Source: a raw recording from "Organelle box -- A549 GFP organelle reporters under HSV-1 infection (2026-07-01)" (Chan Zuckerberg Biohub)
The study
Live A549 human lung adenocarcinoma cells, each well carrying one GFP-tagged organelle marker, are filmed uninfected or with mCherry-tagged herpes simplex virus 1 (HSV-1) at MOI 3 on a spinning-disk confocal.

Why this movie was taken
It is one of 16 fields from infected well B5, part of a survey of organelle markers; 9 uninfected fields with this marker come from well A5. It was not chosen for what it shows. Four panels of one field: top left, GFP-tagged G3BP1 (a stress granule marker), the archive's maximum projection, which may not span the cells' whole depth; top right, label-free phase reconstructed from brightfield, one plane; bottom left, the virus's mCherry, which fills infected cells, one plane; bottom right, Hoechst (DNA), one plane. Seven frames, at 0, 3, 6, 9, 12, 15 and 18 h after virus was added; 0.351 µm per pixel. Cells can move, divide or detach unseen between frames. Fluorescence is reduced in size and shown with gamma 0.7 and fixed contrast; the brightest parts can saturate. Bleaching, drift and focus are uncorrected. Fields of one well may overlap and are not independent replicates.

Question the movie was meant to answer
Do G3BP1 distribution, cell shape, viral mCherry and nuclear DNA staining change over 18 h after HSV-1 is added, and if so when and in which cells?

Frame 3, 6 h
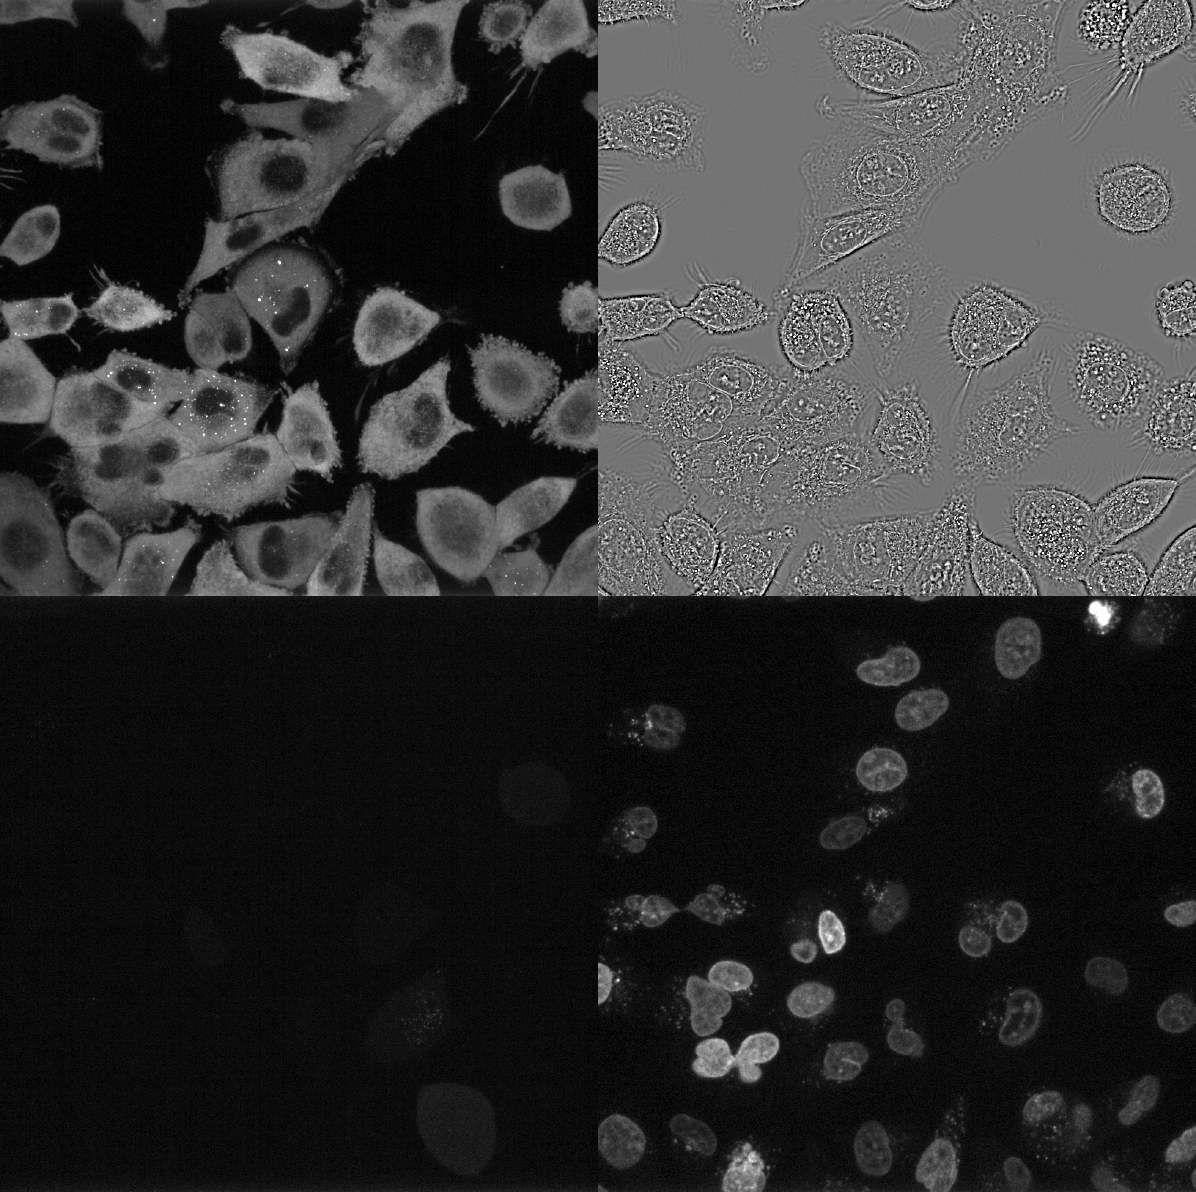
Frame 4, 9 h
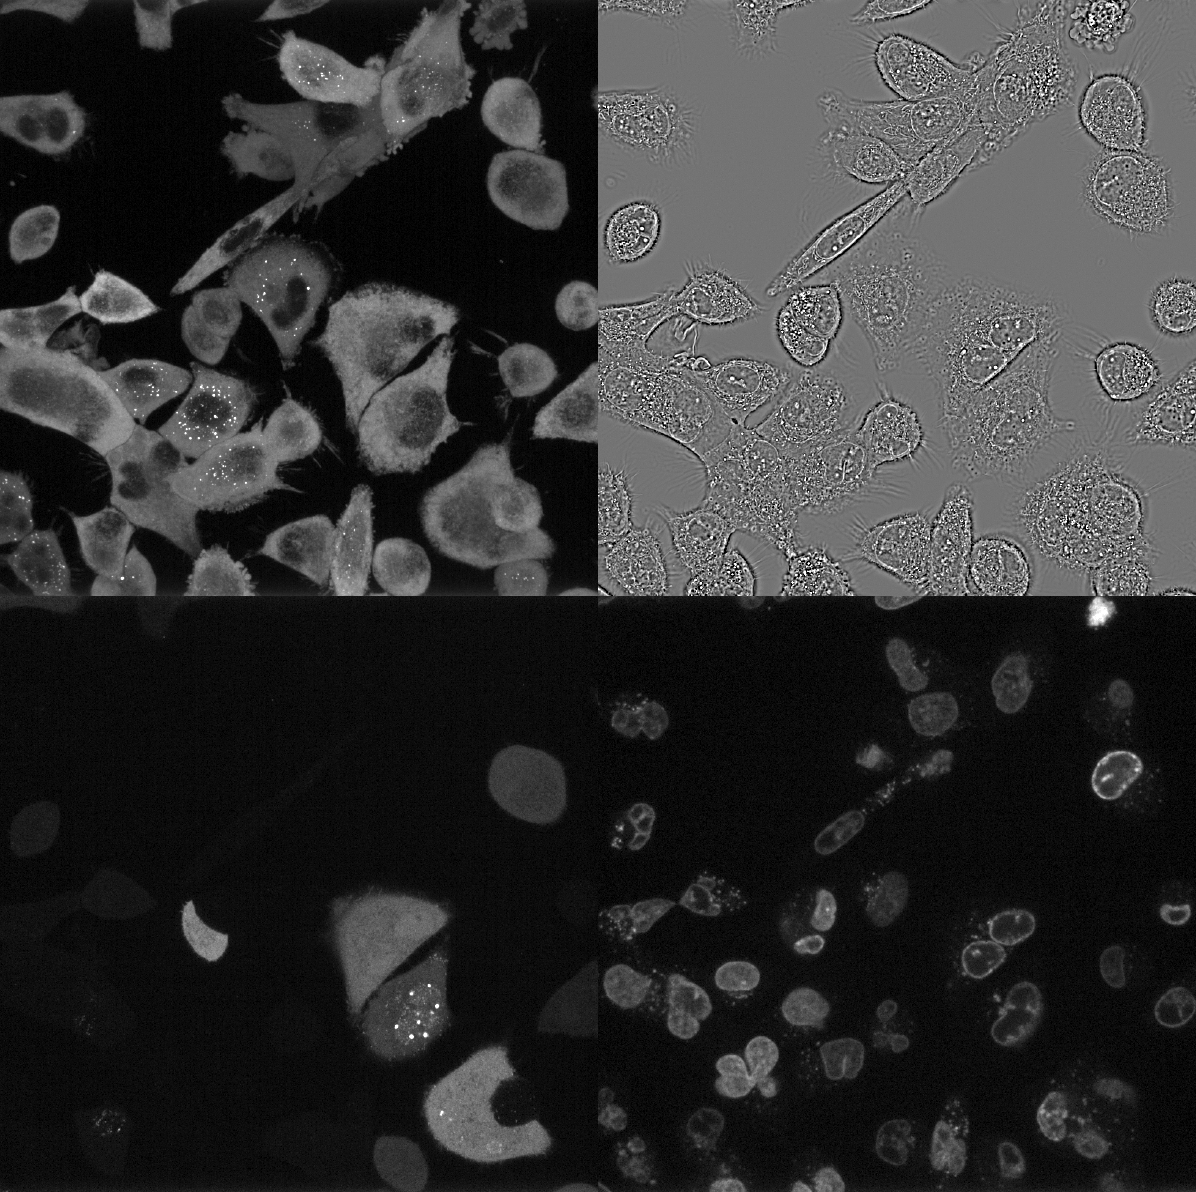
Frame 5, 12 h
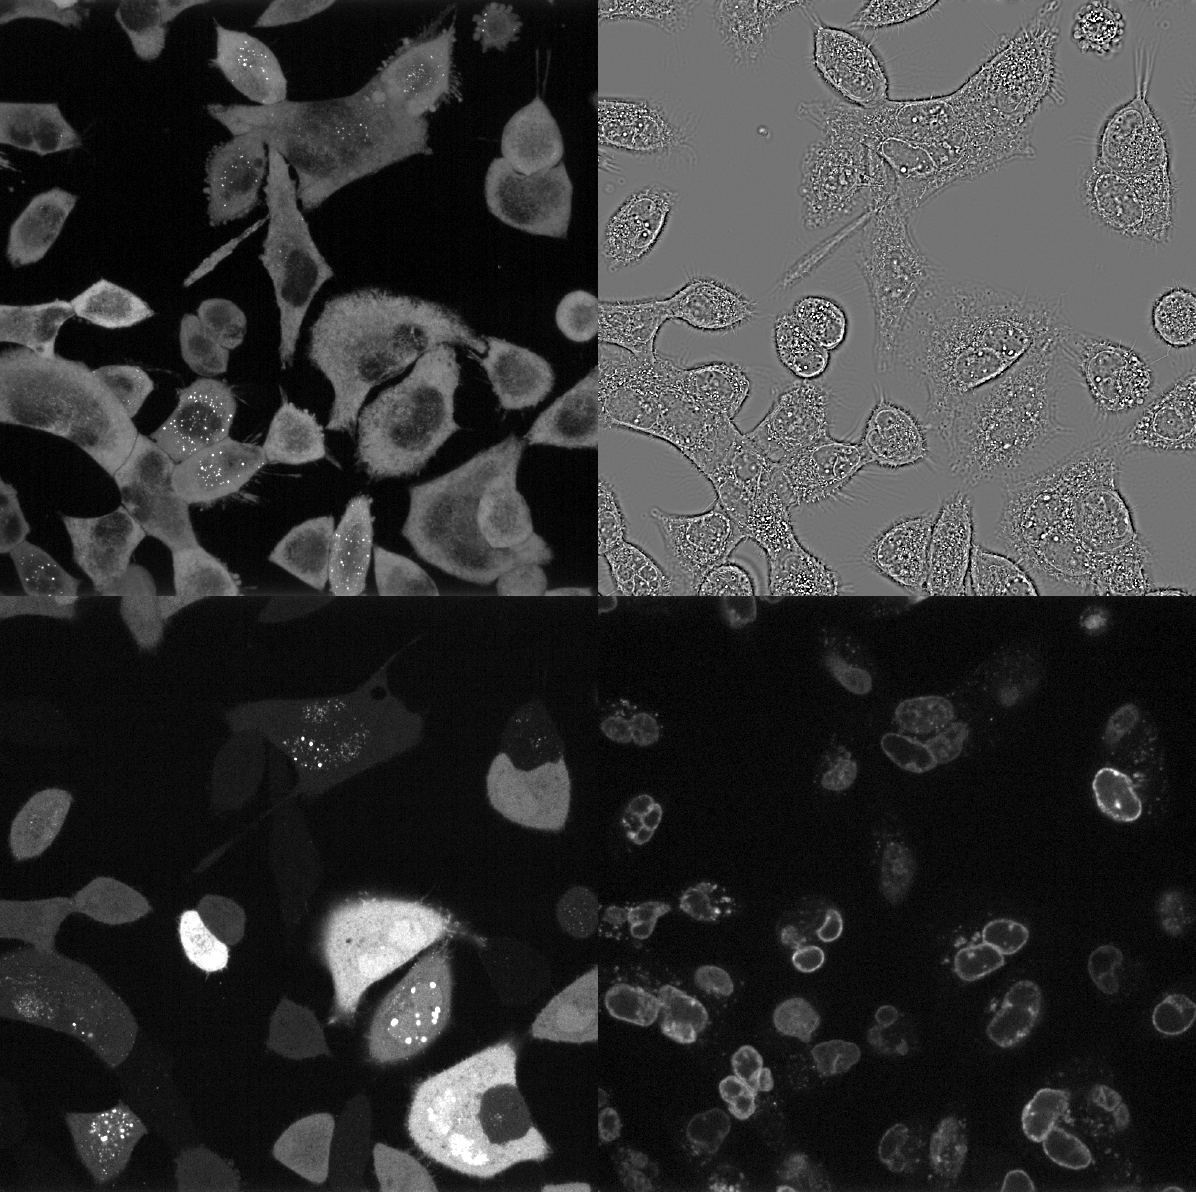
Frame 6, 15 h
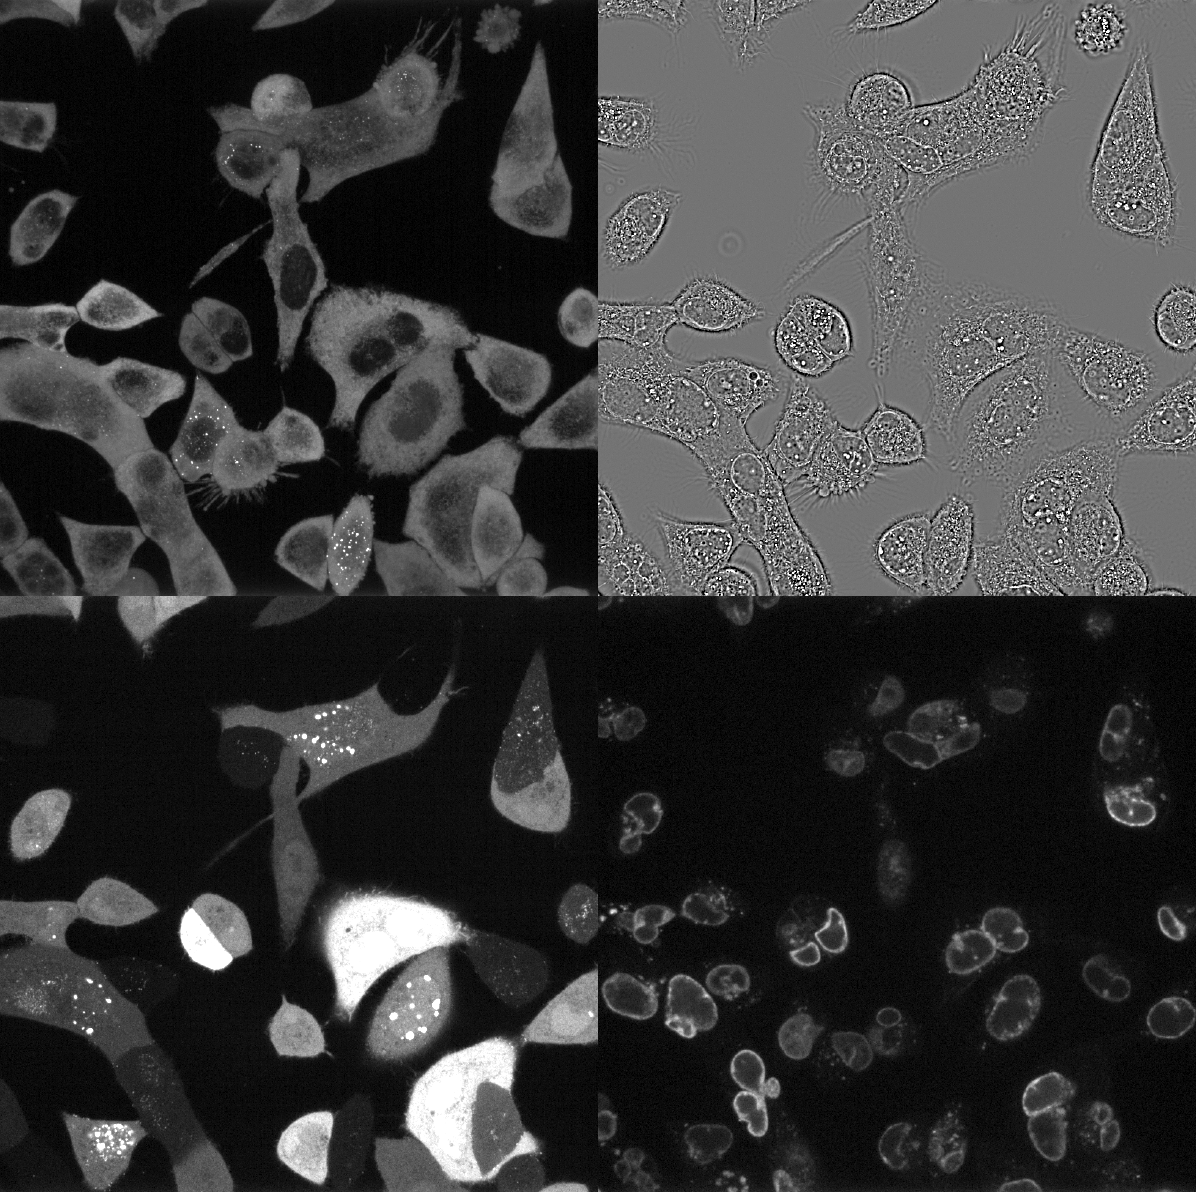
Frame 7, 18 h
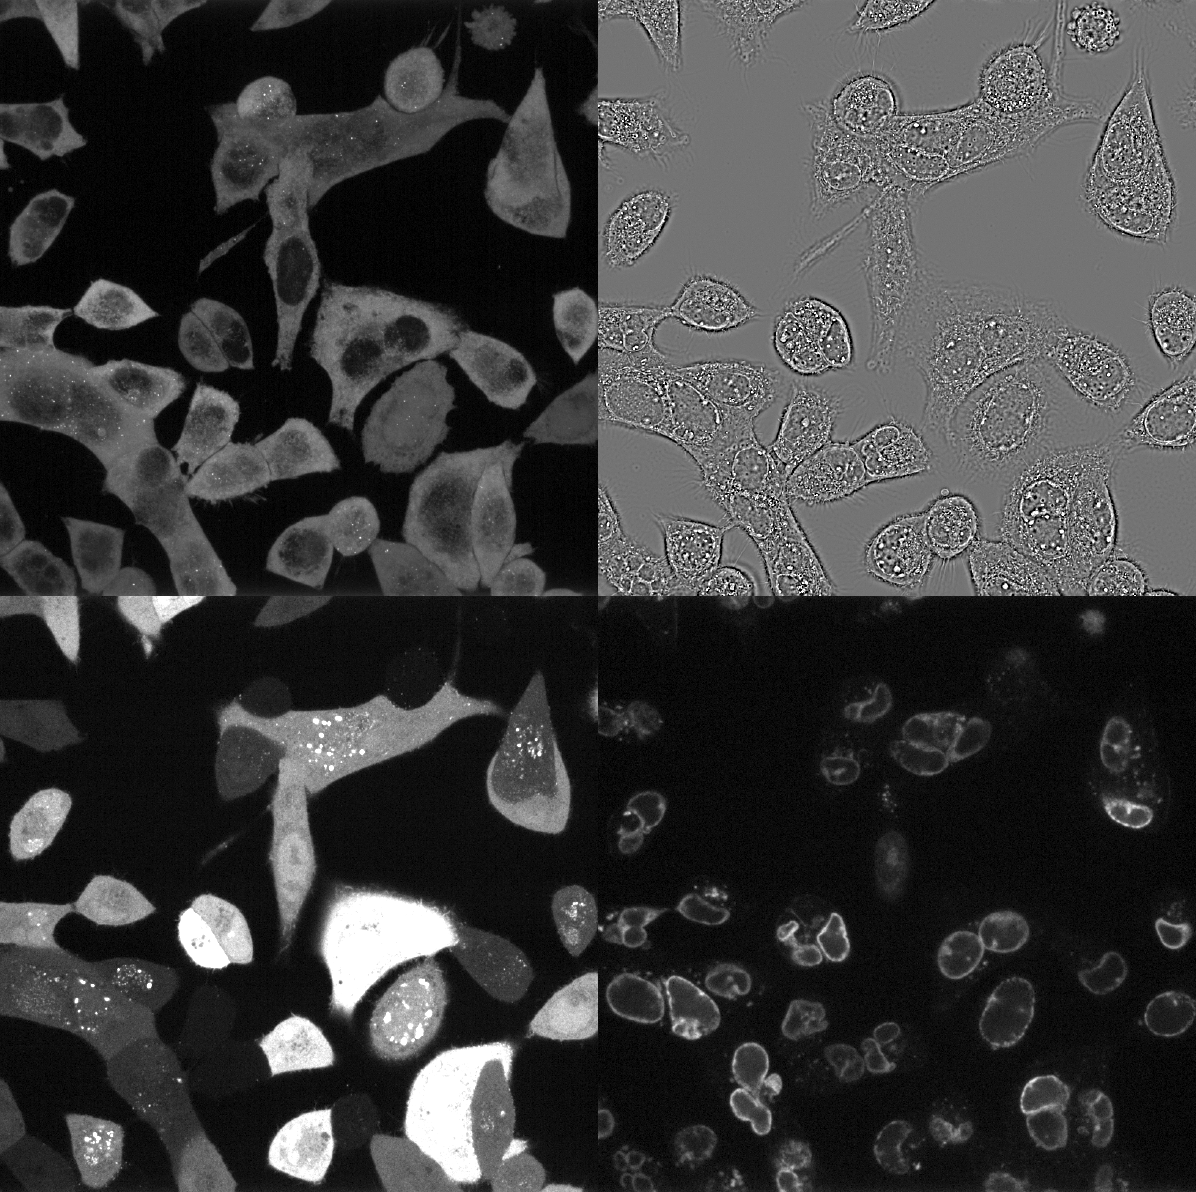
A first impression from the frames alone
Infected cells seem to fall into two reporter types: moderate mCherry with large nuclear puncta, or diffuse, often very bright mCherry without obvious puncta. The frames show the two abutting cells, both clearly positive by 9 h, following different courses. The lower cell has puncta from 6 h, and its diffuse mCherry later levels off. The upper cell shows no obvious puncta at 9 h, before saturation, and becomes one of the brightest in the field. Puncta also occur in the upper sheet, large left cell and elongated upper-right cell, whose diffuse signal is lower. The background says only that mCherry fills infected cells, so two forms are unexplained. Infection age alone fits poorly, because the punctate lower cell was among the first with reporter. Inference: cells may differ in the balance of viral gene classes or in viral genome dose, the virus stock may contain variants with differently processed tag, or the tagged product may be sequestered in some nuclei. Saturation could hide puncta in the brightest cells from 12 to 15 h, and a single plane could miss some.

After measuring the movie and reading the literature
Infected cells differ in bright viral nuclear dots
Some herpes-infected cells gather the red viral label into bright dots, often in the nucleus, while others show it only evenly spread; of 93 tracked nuclei 15 always scored dotted, 56 never did and 22 changed, and a link with dimmer glow did not hold up.

What could not be tested comes first: the tag, stock purity, genome dose and capsid content. The cause of the difference is therefore open.

What is seen is real. In this well some infected cells gather viral mCherry into bright dots while others show an even glow. Of 93 tracked nuclei in four infected fields, 15 always scored punctate, 56 never and 22 changed. In the reader's pair at 9 h the lower cell has strong nuclear dots; its brighter, unsaturated neighbour has none, and dots copied onto it would have been plain. Dots rarely coincide with GFP spots and none were found in the uninfected field. They are mainly nuclear in the main field; elsewhere many are not.

Whether these are two types cannot be settled. For: 71 of 93 tracks did not switch, and two-component fits beat one, per frame and per track. Against: the punctate component is broad, the second mode vanishes with wider smoothing, and 22 tracks switched, 11 with losses that masking alone does not explain. Some switches are score noise or overlapping cell edges.

The claim that punctate cells are moderate and diffuse cells brighter does not hold generally. Pooled at 15 h punctate cells are dimmer, but 0 of 4 fields show this significantly at 18 h, cells punctate at 9 h were later the brighter group, and growth from 12 to 18 h was equal. Cells with bright glow and dots occur.

The data's form matters. mCherry is one plane, size-reduced, clipped and seven frames long. Dots outside the plane are missed, and bright glow hides them from 12 h. Masking does not account for most nuclei that never scored: 50 of 56 had two or more frames where a spot of amplitude 20 would be called, but only 15 at amplitude 10. Fields share one well.

My inference, about 55%, is that one tagged product partitions variably between a soluble pool and foci. The nearest opened paper, PMC3432071, reports HSV-1 VP26 fusions forming nuclear aggregates in 25% of nuclei at 6 h and 70% at 10 h, beside single-capsid and grainy nuclei. New here is only the tracking against diffuse level, in A549 with an unnamed tag. A mixed stock or dose effect stays possible. A named construct, raw z stacks and capsid staining would decide.

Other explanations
1) Mixed stock (fusion plus free, cleaved or altered mCherry), about 18%. For: 71 of 93 tracks do not switch; BIC favours two components; fluorescent fusion stocks are reported to revert (PMC5977239) and recombine (PMC4664988). Against: 16 of 93 gain puncta later; equal later growth; no clean gap.
2) Genome dose or gene-class balance sets the form, about 15%. For: onset and level vary between cells. Against: onset time does not order the groups; weak link with brightness. Untestable here; may overlap the best reading.
3) Plane, saturation and score noise make most of the difference, about 10%. For: one mCherry plane; masking; overlap edges and score noise create some switches (main #28; 9 tracks go both ways). Against: pair implant at 9 h; 50 of 56 never-tracks callable at amplitude 20.
4) GFP bleed-through or autofluorescent granules, about 2%. Against: little overlap with GFP spots, none found in the uninfected field.

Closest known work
PMC3432071 (opened, passages): nearest. HSV-1 VP26 fluorescent fusions; nuclei classed as none, single capsids, grainy or aggregates; GFP-VP26 aggregates in 25% of nuclei at 6 h and 70% at 10 h, depending on tag, cell type and time. Same: only part of the population has large nuclear puncta, some from about 6 h. Differs: known tag, Vero cells fixed for the count. Left as new: per-nucleus tracking of puncta against diffuse level in A549 with this unnamed mCherry virus.
PMC4664988 (opened, passages): review; nuclear 'assemblons' are dead-end aggregates of capsid proteins; viral transgenes can recombine or revert. Differs: no two-form comparison seen in the passages.
PMC6570482 (opened, passages): ICP4 reporter goes from diffuse nuclear to nuclear foci to cytoplasmic foci, about 100-fold variation. Differs: here puncta do not follow one order and mCherry fills the cytoplasm.
PMC5977239 (opened, passages): VP26-mNeonGreen HSV-2, nuclear, cytoplasmic and membrane fluorescence, occasional cells without distinct pattern. Differs: HSV-2, no aggregates.
PMC7948757 (opened, passages): dual reporters, cells at different stages together. Differs: other tags.
PMC12716837 (opened, passages): eYFP-VP26 puncta; cells progress at different rates. Differs: cryo-fixed endpoint.

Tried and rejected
GFP bleed-through: rejected. Saturation as sole cause: rejected for the pair at 9 h, upheld from 12 h, and insufficient for large puncta in most never-tracks. Infection age as sole cause: rejected. Faster growth of diffuse cells: not found. First spot score dropped because it caught cell edges. My earlier wording of a plainly continuous distribution was withdrawn: the per-track fit favours two components and modes depend on bandwidth. Formatting errors stopped checks partway; the tests missed in a check were rerun in 31; the last check in 31 (an uninfected count) was not rerun, and a check covers uninfected spots. Main is the first reader's own field and has more punctate tracks (8 of 23 always) than the others (7 of 70).

